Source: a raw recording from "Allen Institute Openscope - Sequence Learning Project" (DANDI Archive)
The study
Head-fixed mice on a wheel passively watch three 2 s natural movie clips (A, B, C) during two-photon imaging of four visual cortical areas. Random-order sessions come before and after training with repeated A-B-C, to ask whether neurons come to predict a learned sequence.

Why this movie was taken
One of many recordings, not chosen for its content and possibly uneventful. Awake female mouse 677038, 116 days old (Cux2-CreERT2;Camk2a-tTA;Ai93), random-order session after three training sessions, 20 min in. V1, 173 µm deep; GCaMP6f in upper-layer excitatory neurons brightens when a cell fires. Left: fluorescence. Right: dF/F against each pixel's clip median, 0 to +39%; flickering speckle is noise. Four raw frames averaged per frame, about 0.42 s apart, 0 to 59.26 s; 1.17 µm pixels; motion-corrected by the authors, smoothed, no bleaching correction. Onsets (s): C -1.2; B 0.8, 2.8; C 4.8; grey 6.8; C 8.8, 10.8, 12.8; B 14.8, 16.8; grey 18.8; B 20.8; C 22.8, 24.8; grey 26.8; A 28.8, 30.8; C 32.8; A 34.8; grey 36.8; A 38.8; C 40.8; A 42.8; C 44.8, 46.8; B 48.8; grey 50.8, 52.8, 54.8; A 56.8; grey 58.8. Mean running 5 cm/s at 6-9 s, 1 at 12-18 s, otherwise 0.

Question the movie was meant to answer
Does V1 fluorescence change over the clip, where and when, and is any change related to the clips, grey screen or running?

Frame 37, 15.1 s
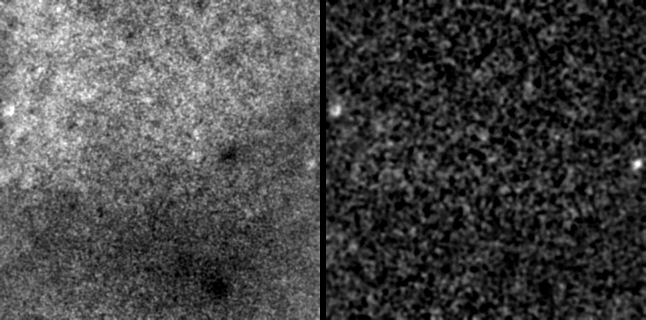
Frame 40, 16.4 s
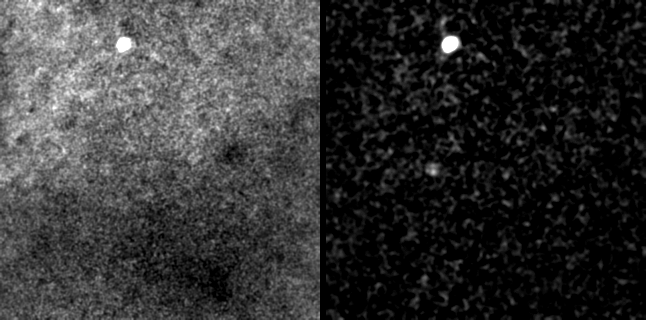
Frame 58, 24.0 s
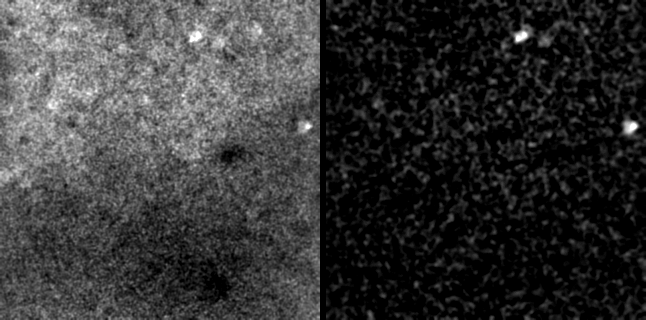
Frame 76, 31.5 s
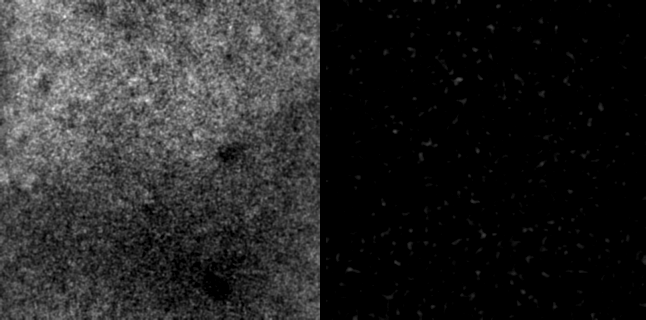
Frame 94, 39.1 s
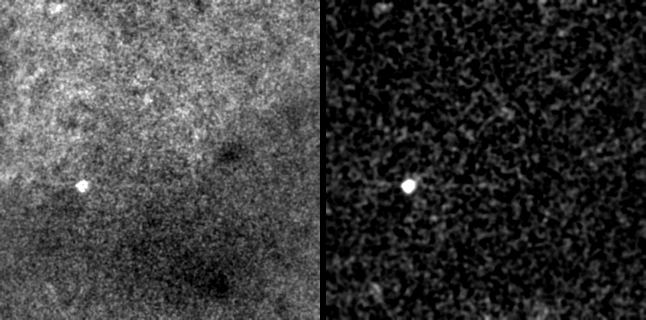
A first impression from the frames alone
The early-A neuron's only failure is the only immediate A-to-A repeat. Seen: this neuron saturates dF/F near A's onset in five of six presentations (29.0, 34.9, 39.1, 43.3, 57.2 s). It is dark 0.3 and 0.7 s into the A that began at 30.8 s. The notes called this unreliable, but the stimulus list shows that the missed A is the only one preceded by A; the others follow grey or C. On the missed trial the mid-A cells still fire at 31.9 s, so the clip was still driving this patch. Inference: the cell may adapt to its own scene, or need a change of scene. The late-B neuron does not fail on B-to-B repeats (4.2 and 18.1 s), so any such effect would differ between cells. Established: stimulus-specific adaptation occurs in V1. There is only one repeat trial, and one failure in six is expected from any moderately unreliable cell.

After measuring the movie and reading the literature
One neuron skipped a clip shown twice running
A mouse visual-cortex neuron that lit up at the start of a short film clip on five of six showings stayed dark on the one that directly repeated the clip, but a single miss cannot be told from chance, and a small sample of other neurons showed no general drop on repeats.

The test that matters, sorting this neuron's A trials over the whole session by what came before, with eye and pupil data, cannot be run on this clip. What can be said is as follows.

One upper-layer V1 neuron fires within half a second of clip A starting on five of six showings. On the sixth, the only A that followed A, it is silent. This is in the pixels: 41-50% on the five (z > 11) and no more than 2% (z <= 0.7) on the repeat, without drift. Averaging four frames could hide a tiny or very brief response, not a usual one, which fills 2-3 averaged frames. Cells tuned to the middle of A did fire on that trial, so the clip was driving the field.

The cause is untested. One failure in six lands on the single repeat by chance one time in six, and a cell active on every non-repeat but no repeat arises in 27-47% of label shuffles. The neuron is not purely an A cell: it fired strongly in 1 of 10 C's and weakly at the start of two C's that followed C.

Other cells give no sign of a general drop. Nine onset-active cell-clip pairs, one from this movie and eight from the same mouse's other sessions, responded on 16 of 19 immediate repeats and 24 of 40 other showings. Five A-active onset cells in the same mouse's other sessions responded on 7 of 8 A-to-A repeats. Over 2 s windows, 24 pairs, 22 of them from this mouse, had a higher response rate on repeats in 15, equal in 6 and lower in 3. This is mainly one mouse's V1.

Three things weaken that. Few comparison cells are as reliable as this one: at a matched onset criterion (z > 3), misses were 1 of 5 repeats, this cell, and 1 of 9 non-repeats. The size and significance of the population difference depend on threshold. And one late-A cell in another session did respond less on repeats (z 9 against 22). The index cell could not be followed: its matched soma a week earlier answered no A.

Nearest known work: movie responses in mouse V1 are sparse, timed episodes with high trial-to-trial variability (PMC8397750), which suffices here. Adaptation to recent stimuli is established, but for gratings it no longer mattered beyond 2 s (PMC10724159), just the interval at which A's opening returns. The record names no paper and describes no such analysis.

My judgement: ordinary failure about 77%, adaptation of this cell about 17%, need for a scene change about 4%. Nothing new is established.

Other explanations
Rival 1: short-lived adaptation of this cell to its scene, about 17%. For: complete failure 2 s after a strong response; its two smallest responses (0.54, 0.74) came 4 s after its last firing, against 0.88-0.89 at 6 s or more, but that is five clipped values. Another cell, (288,48) in rec_16014613, responded on both repeats but more weakly (mean z 9 against 22). Against: 5 A-active onset cells in the same mouse's other sessions responded on 7 of 8 A-to-A repeats (the miss is (119,135), z 1); for gratings in mouse V1, stimuli more than 2 s back no longer influenced population magnitude (PMC10724159), and here the scene recurs after 2 s, at that limit.
Rival 2: the cell needs a change of scene, about 4%. For: A responses followed grey or C only. Against: weak onset responses in 2 C-after-C and none in 1 C-after-grey; these are near threshold, and running at 6-9 s is a confound.
Rival 3: gaze, blink or arousal lapse at 30.8-31.6 s; a possible cause within the 77%, untested. No running recorded; mid-A cells fired about 1 s in.
Rival 4: artefact (motion, sampling, averaging, display), under 2%: shifts <= 0.2 px, normal sampling phase, local-ring subtraction.

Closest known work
Nearest: PMC8397750 (opened, passages): V1 responses to repeated natural movies are sparse, precisely timed episodes with variable gain and high trial-to-trial variability. Same: a brief movie-locked response that can fail. Differs: no preceding-stimulus analysis in the passages read.
PMC10724159 (opened, passages): two-photon adaptation in mouse V1 with gratings and 333 ms movie clips. Same: suppression specific to recent stimuli. Differs: population magnitudes at 3 stimuli/s, influence gone beyond 2 s for gratings, no all-or-none single-cell failure.
PMC8480767 (opened, passages): repeated images move layer 2/3 population activity toward the origin, modelled by short-term depression (1.5 s recovery). Differs: 250 ms images every 750 ms, in a task.
PMC8397766 (opened, passages): movie events often grow or decay over weeks, compatible with the matched soma's silence a week earlier.
PMC10621768 (opened, passages): novel versus familiar gratings, another timescale. PMC7043888 (opened, no matching passage). PMC12803279 (not opened, abstract only): local and global context in V1.
Left as new: nothing established; only the untested idea that one moment of a replayed natural clip adapts in single cells.

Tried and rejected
Motion, focus or missed sampling as cause of the failure: rejected. Following the soma to earlier sessions: day 109 registers well (r about 0.88), with a soma at the predicted site but no response to any A, including the A-A repeat at 38.8 s; largest event z 6.7 at 26.5 s. Day 92 registers less well (r 0.65-0.68), no event above z 3.5. Population test in a 2 s window (24 other pairs, 22 of them from this mouse): response probability higher on repeats in 15, equal in 6, lower in 3; mean 0.84 against 0.60. The three lower are (177,16), 0 of 2 repeats against 3 of 4, not clip-locked, and (107,107) and (169,306), each 0.67 against 0.75. An earlier looser shuffle (at least one cell missing all repeats in 86%) used cells less reliable than this one and is replaced by a check. Leave-one-out held-out rates were 0.57, 0.51, 0.72 on repeats and 0.41, 0.48, 0.47 on non-repeats, again in cells less reliable than this one. Recency-graded responses: suggestive only.

